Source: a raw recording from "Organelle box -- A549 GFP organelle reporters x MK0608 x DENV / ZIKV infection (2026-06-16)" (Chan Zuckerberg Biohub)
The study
Live A549 human lung adenocarcinoma cells carrying one GFP organelle marker and one mCherry virus reporter are filmed with or without dengue or Zika virus, in the antiviral MK-0608 (an inhibitor of viral genome replication) or its solvent DMSO.

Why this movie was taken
It is one of 9 fields of well B6, uninfected cells in 30 uM MK-0608, a drug-only control for the Zika wells; fields may overlap and are not independent replicates. Top left: GFP-tagged G3BP1 (stress granule marker), a maximum projection that may not span the whole cell depth. Top right: label-free phase, one plane. Bottom left: mCherry pAL17, a ZIKV translocation sensor; from general knowledge, such sensors are anchored in the endoplasmic reticulum and move into the nucleus once cut by the viral protease. Bottom right: merge, GFP green, mCherry magenta. Spinning-disk confocal, 0.353 µm per pixel; 4 frames at 0, 6, 12 and 18 h after the first, so events between frames are unseen. Fluorescence is reduced in size, gamma 0.7, fixed contrast, and the brightest parts can saturate; no bleaching, drift or focus correction.

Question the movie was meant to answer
In uninfected cells given MK-0608, do the distributions of G3BP1 and the ZIKV sensor, and the cells themselves, change over 18 h, and if so how?

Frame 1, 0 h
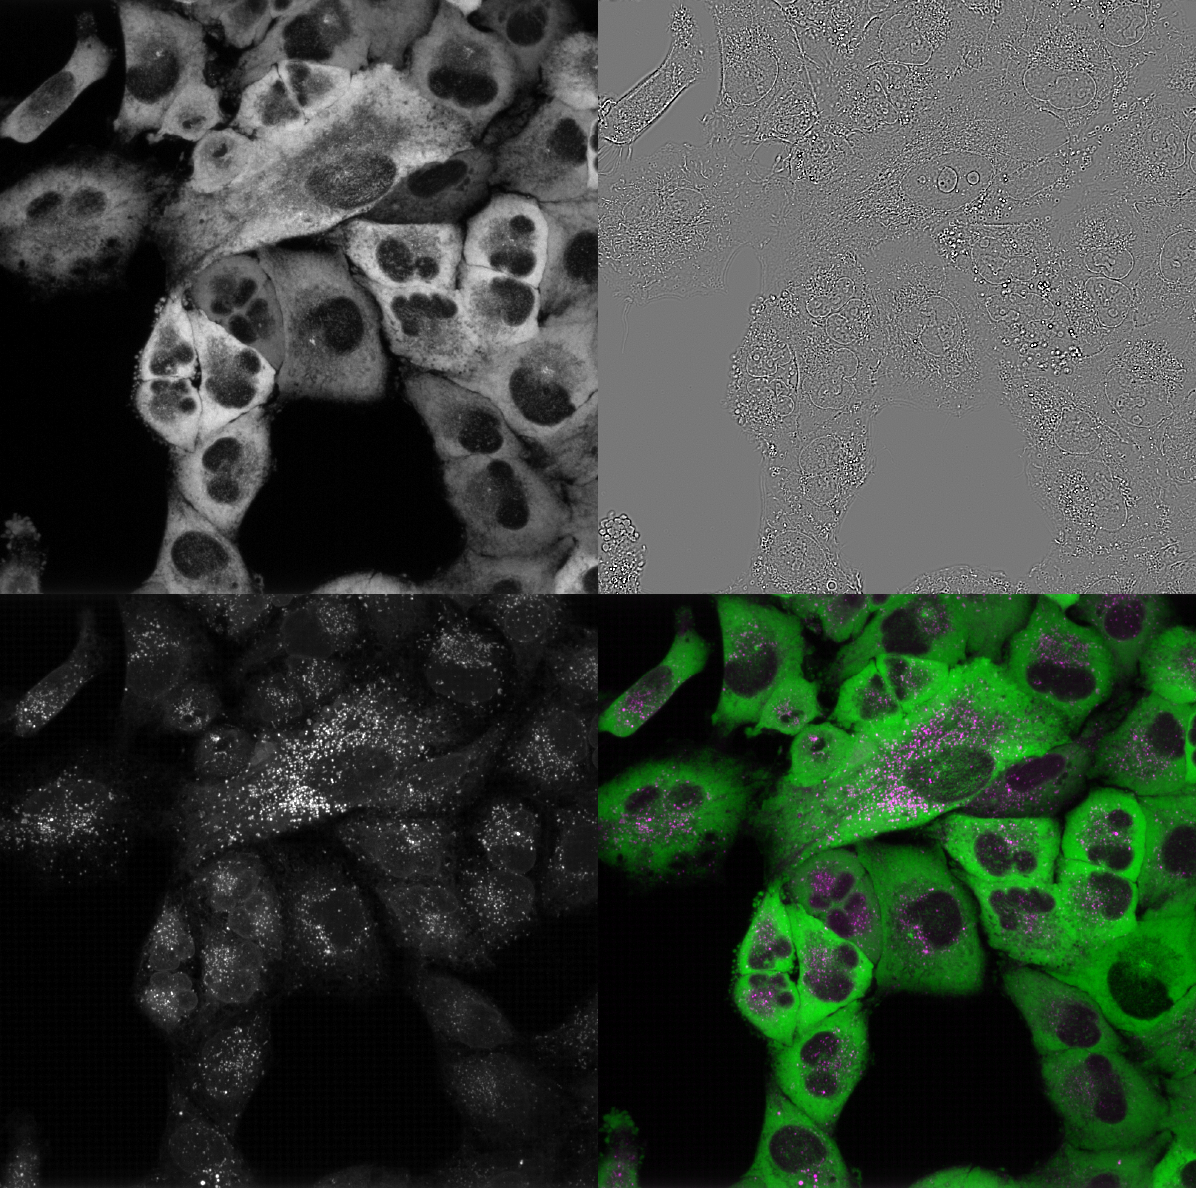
These A549 cells carry two reporters of what a flavivirus could do, but there is no virus here. G3BP1 is a cytoplasmic RNA-binding protein; in other work it condenses with untranslated mRNA into stress granules when translation initiation stalls. The ZIKV sensor should stay tethered to the ER until the viral protease frees it to enter the nucleus, as a similar ER-anchored reporter does in infected but not mock cells [PMC9640912]. MK-0608, a nucleoside analogue aimed at the viral polymerase, has no viral target in these cells, so the field asks whether the drug alone stresses them or mimics a sensor response.

At this first time point G3BP1 is dispersed: it fills the cytoplasm, is largely excluded from interphase nuclei and forms no clear stress granules, so translation is probably not broadly arrested. Its level differs between neighbours, likely reflecting uneven expression. The sensor is brightest in perinuclear puncta, densest in one large, spread cell; these may be lysosomes, where mCherry keeps fluorescing [PMC3931630], or aggregates. Beneath them lies a weak haze with thin rims around many nuclei, fitting a tethered pool in the ER and nuclear envelope. Signal over nuclei is about as strong as just outside them: the baseline without protease.

The cells are dividing already. Two small, rounded neighbours beside the large cell hold narrow, irregular zones that exclude G3BP1, probably condensed chromosomes of sisters late in mitosis. Many other cells have lobed or multiple nuclei, suggesting earlier faulty divisions; uninfected cells in solvent look the same, so the drug is not needed for this shape.

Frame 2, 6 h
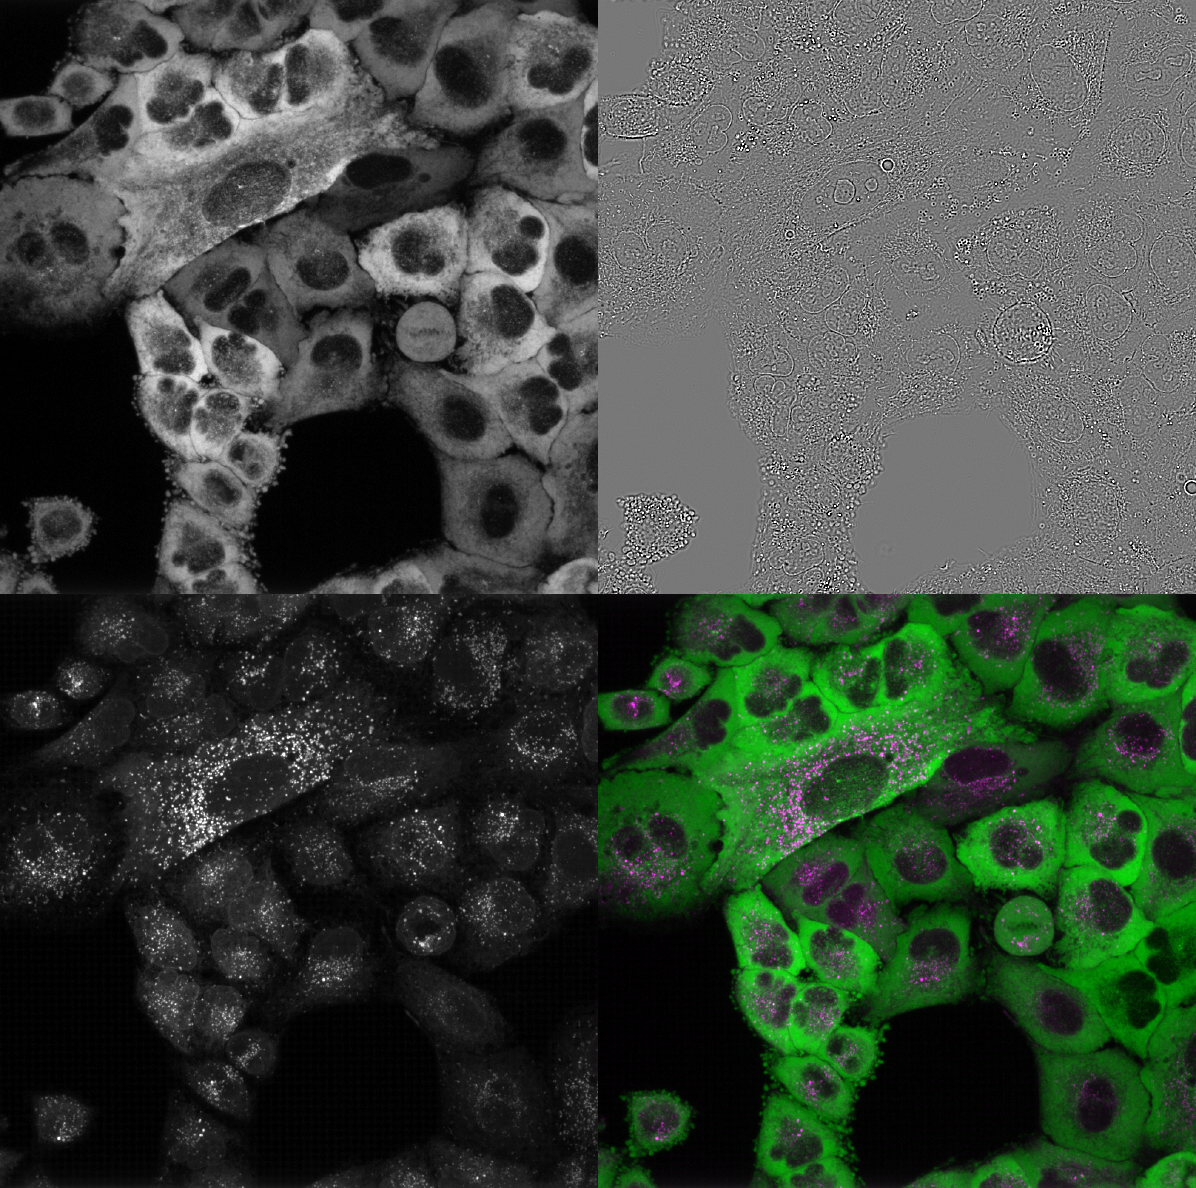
The cells are still cycling, moving and filling space in the presence of MK-0608; bare ground has shrunk from about 27% to 19% of the field. One cell has rounded up in mitosis: G3BP1 now spreads through the whole cell because the nuclear envelope has broken down, leaving a narrow dark band where aligned chromosomes exclude it, consistent with metaphase. Its sensor is cleared from the central spindle region and lies around it, with most bright puncta clumped on one side of the plate, as organelles and ER are often pushed aside in mitosis. Two smaller cells now occupy the place of a single broad cell above the main gap, so it probably divided in between, though the division itself was unseen.

The strand of cells left of the gap has also gained cells. Two small, rounded cells sit where one broader cell was, and the smooth oval nucleus below them has given way to lobed nuclei in smaller cells, again suggesting division. The rounded pair beside the large cell has gone, and flat cells with lobed nuclei fill that area.

Elsewhere G3BP1 stays dispersed without stress granules, and interphase nuclei gain no obvious sensor. In the large spread cell the puncta have redistributed more evenly around the nucleus, probably by vesicle transport rather than protease cleavage.

More beaded protrusions fringe the strand, including its small new cells. These may be blebs or retraction remnants left by division or movement; the cells keep intact outlines, so death is not shown.

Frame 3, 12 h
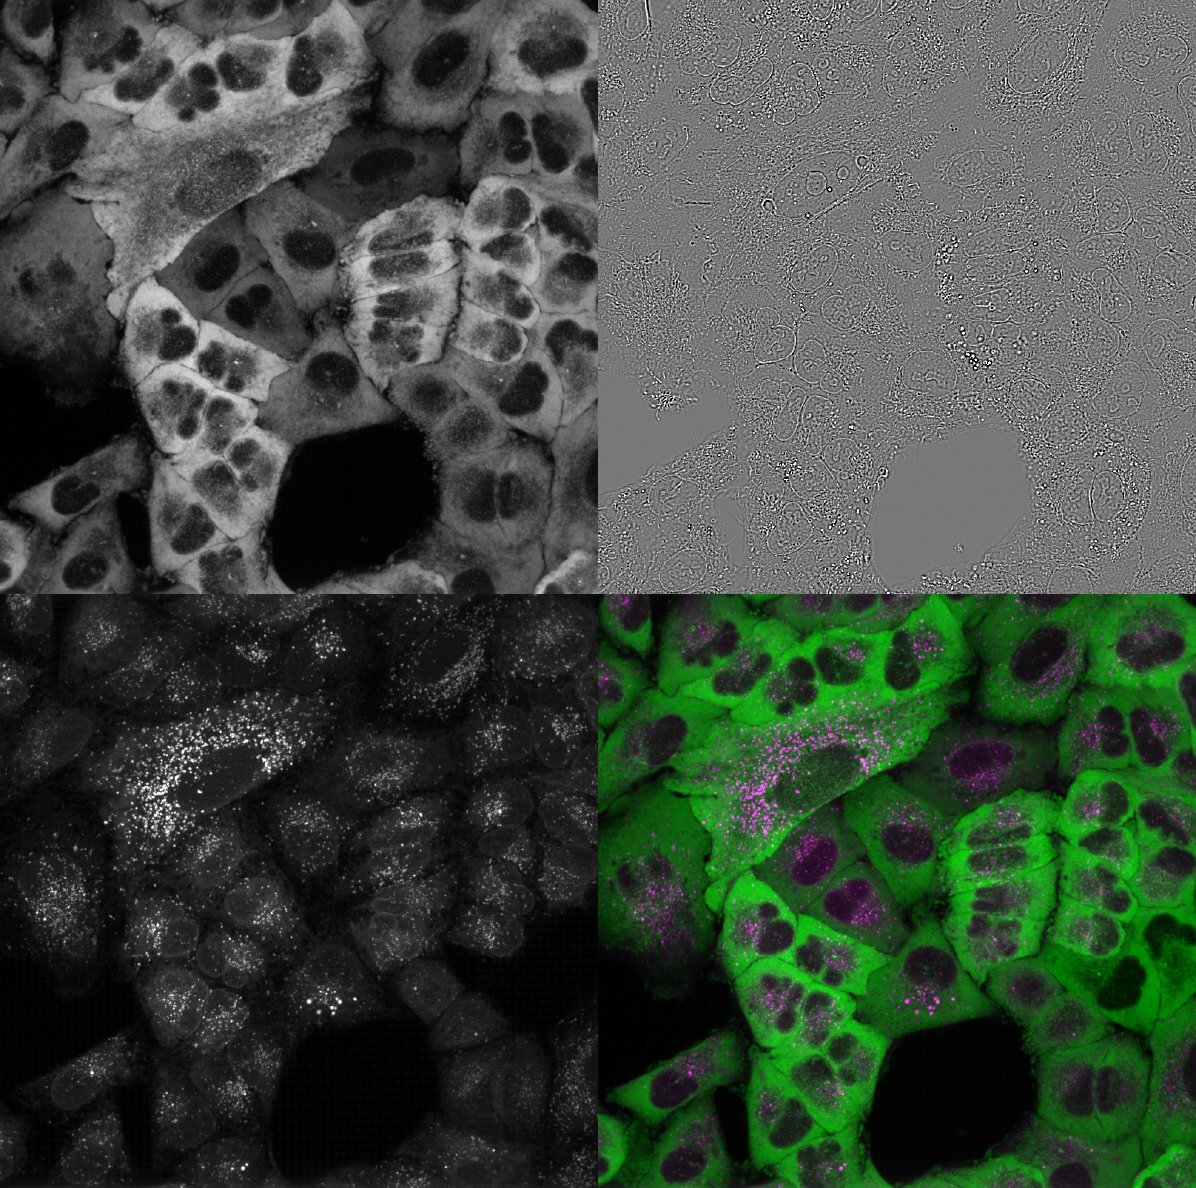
The cells keep proliferating in MK-0608, and several appear to have completed division. The metaphase cell is gone. Where it and its bright neighbour sat there is now a tight stack of four narrow cells, probably two daughter pairs, with flattened nuclei. A second column of four beside it occupies a place that held two cells. At the gap's edge two small, dim cells replace one, with beaded edges and nuclei that exclude G3BP1 only weakly; they are probably recent sisters still rebuilding nuclear compartments, although individual lineages cannot be traced across 6 h. Below them two nuclei lie pressed together where one was, with no certain border between them, so that cell may be binucleate or only just divided. Many nuclei remain lobed, so the cells probably cycle despite imperfect nuclear reassembly.

The strand left of the gap has lost its beaded fringe and spread with smoother edges, which argues against dying blebs. The new stack keeps a fringe like that of the bright cells it replaced, so the fringe is not a sign of one stage alone.

G3BP1 stays dispersed apart from isolated tiny dots. In one cell above the gap, the sensor has gathered into fewer, larger puncta, perhaps by lysosome fusion or aggregate growth. In the two small dim cells the sensor is nearly even across nucleus and cytoplasm, with few puncta. Signal over the nuclei is somewhat stronger than in the cell they replaced, but it remains weak, and because G3BP1 is also less excluded there, recent mitosis or overlying cytoplasm explains it better than protease release.

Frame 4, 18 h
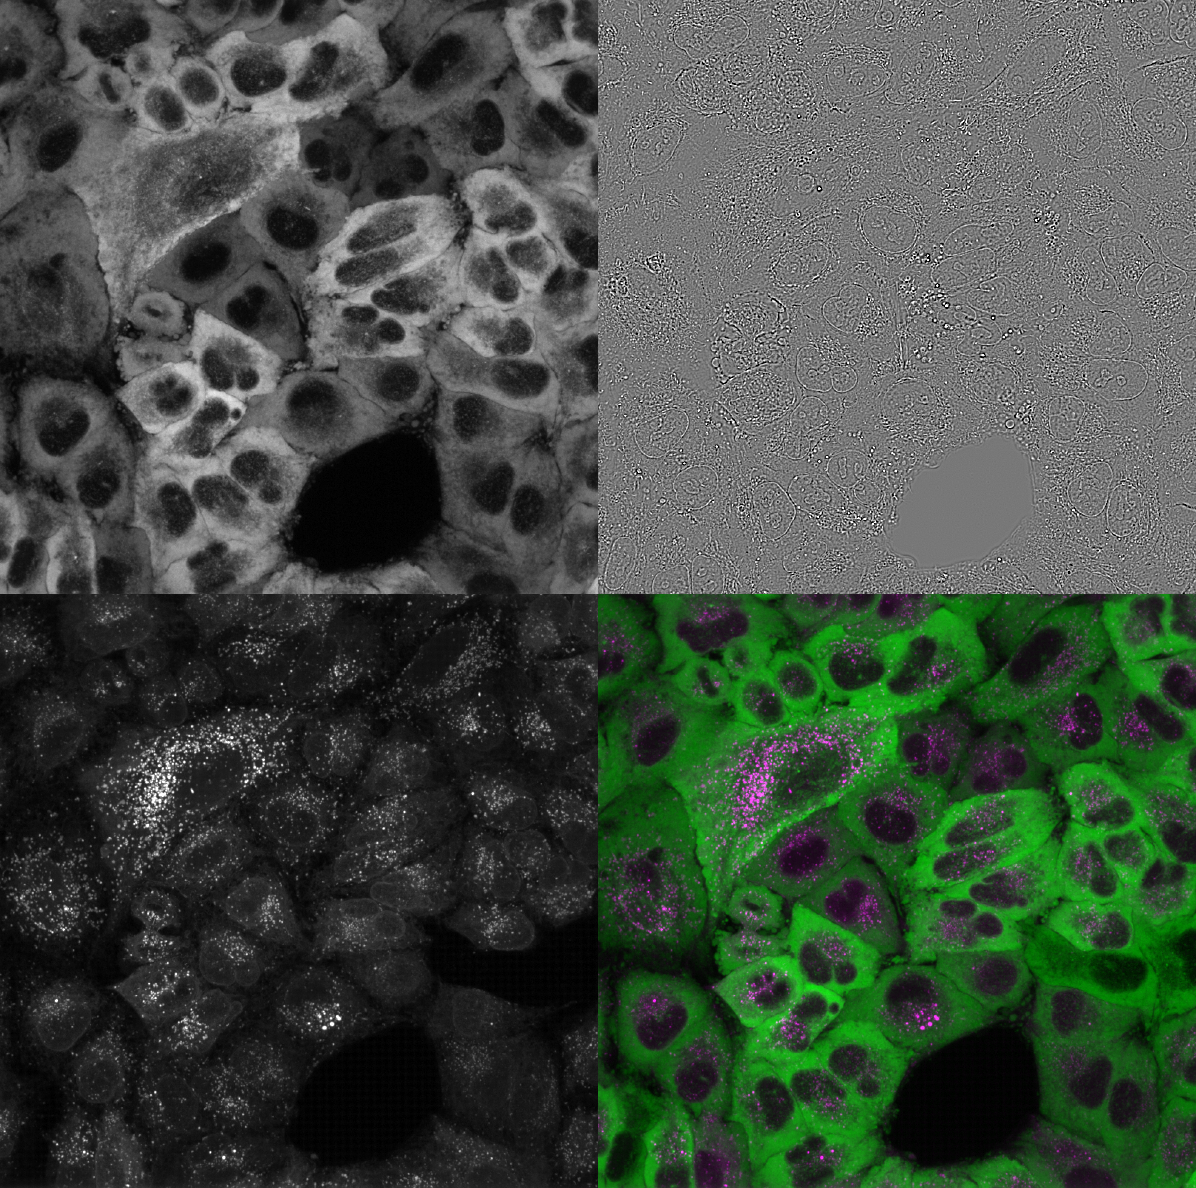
The cells keep dividing and moving in MK-0608, and bare ground falls from about 10% to 5% of the field. The clearest case is the dim-G3BP1 cell beside the large spread cell: its place is now held by two equally dim cells, whose shared low expression suggests sisters. Their nuclei are lobed where the earlier one was a smooth oval, supporting the idea that lobing arises at mitotic exit; cells in solvent have such nuclei too, so the drug need not be the cause. Two small, bleb-fringed neighbours at the large cell's tip each hold a narrow zone that excludes G3BP1, the two lying roughly parallel, as expected of separated chromosome sets in sisters finishing mitosis; dying cells are less likely. Another two small rounded cells above the large cell, one with a similar bar, are probably a second such pair.

Neighbours have moved or divided into the left gap and closed it, and the main gap has narrowed.

G3BP1 remains dispersed, without clear stress granules. The sensor remains largely punctate, and the cell above the gap keeps its few large puncta; no obvious new nuclear accumulation appears. By this time many cells in an untreated Zika field show bright sensor in the nucleus and coarse G3BP1 condensates, so both changes would be recognisable here. One G3BP1-positive cell at the right lacks visible sensor, as that place has in every earlier frame, so it could not report cleavage.

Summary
Uninfected A549 cells kept cycling, moving and filling space for 18 h in MK-0608, while both reporters largely kept their resting distributions. G3BP1 stayed dispersed in the cytoplasm and mostly out of interphase nuclei, with no clear stress granules, so a broad translation arrest is unlikely. The sensor stayed mainly in perinuclear puncta over a weak haze with rims around many nuclei, fitting a tethered ER and nuclear-envelope pool. A probable late-mitotic pair was present at 0 h, one cell was in probable metaphase at 6 h, with G3BP1 throughout except over the chromosome plate, and two small pairs were probably finishing mitosis at 18 h. Likely daughters filled the left strand by 6 h and stood in tight stacks by 12 h, and by 18 h two equally dim cells replaced one dim cell. Beaded protrusions on the left strand at 6 h gave way to smoother, spread edges by 12 h, fitting recovery rather than death. Bare ground fell from about 27% to 5% of the field: the left gap closed and the main gap shrank.

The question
Largely answered for this field. Across all four frames, G3BP1 shows no lasting redistribution: it spreads through mitotic cells and otherwise forms only isolated tiny dots. The sensor shows no protease-like nuclear accumulation: its median level over nuclei stays 1.0 to 1.1 times that just outside, whereas in one Zika field in DMSO it rises from about 1.0 to 1.7, with many bright nuclei and coarse G3BP1 condensates. Two probable new daughters at 12 h have weak, even sensor, best explained by recent mitosis. Puncta shift within cells and enlarge in one cell by 12 h. The cells change most, becoming more numerous and crowded. Two uninfected DMSO fields fill in similarly (bare ground 33% to 8% and 37% to under 1%) and have the same lobed nuclei, so no drug effect stands out. A modest slowing cannot be excluded from so few fields; 6 h gaps could hide transient granules; and sensor competence was shown in another well, not in these cells.

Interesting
1. Many nuclei are lobed or multiple from 0 h, and two probable sisters have lobed nuclei at 18 h where the earlier nucleus was oval. DMSO cells look alike, so this is probably a trait of the line, arising from faulty mitotic exit; confidence is high for the shape, moderate for the cause. Filming labelled histone and lamin every few minutes would test it.

2. The large spread cell stays undivided in every frame, with dense sensor puncta and weak nuclear exclusion of G3BP1. It may be polyploid or senescent, though its flat shape could place cytoplasmic signal over the nucleus; confidence is low. DNA content, p21 and EdU staining, plus optical sections, would help.

3. The sensor is punctate in most cells, with a few large puncta in one, and a G3BP1-positive cell at the right lacks visible sensor in every frame. Lysosomal turnover, since mCherry persists in lysosomes [PMC3931630], and reporter loss or silencing are possible; confidence is moderate and low, respectively. LAMP1 and ER co-labelling and sorting of negative cells would test these.

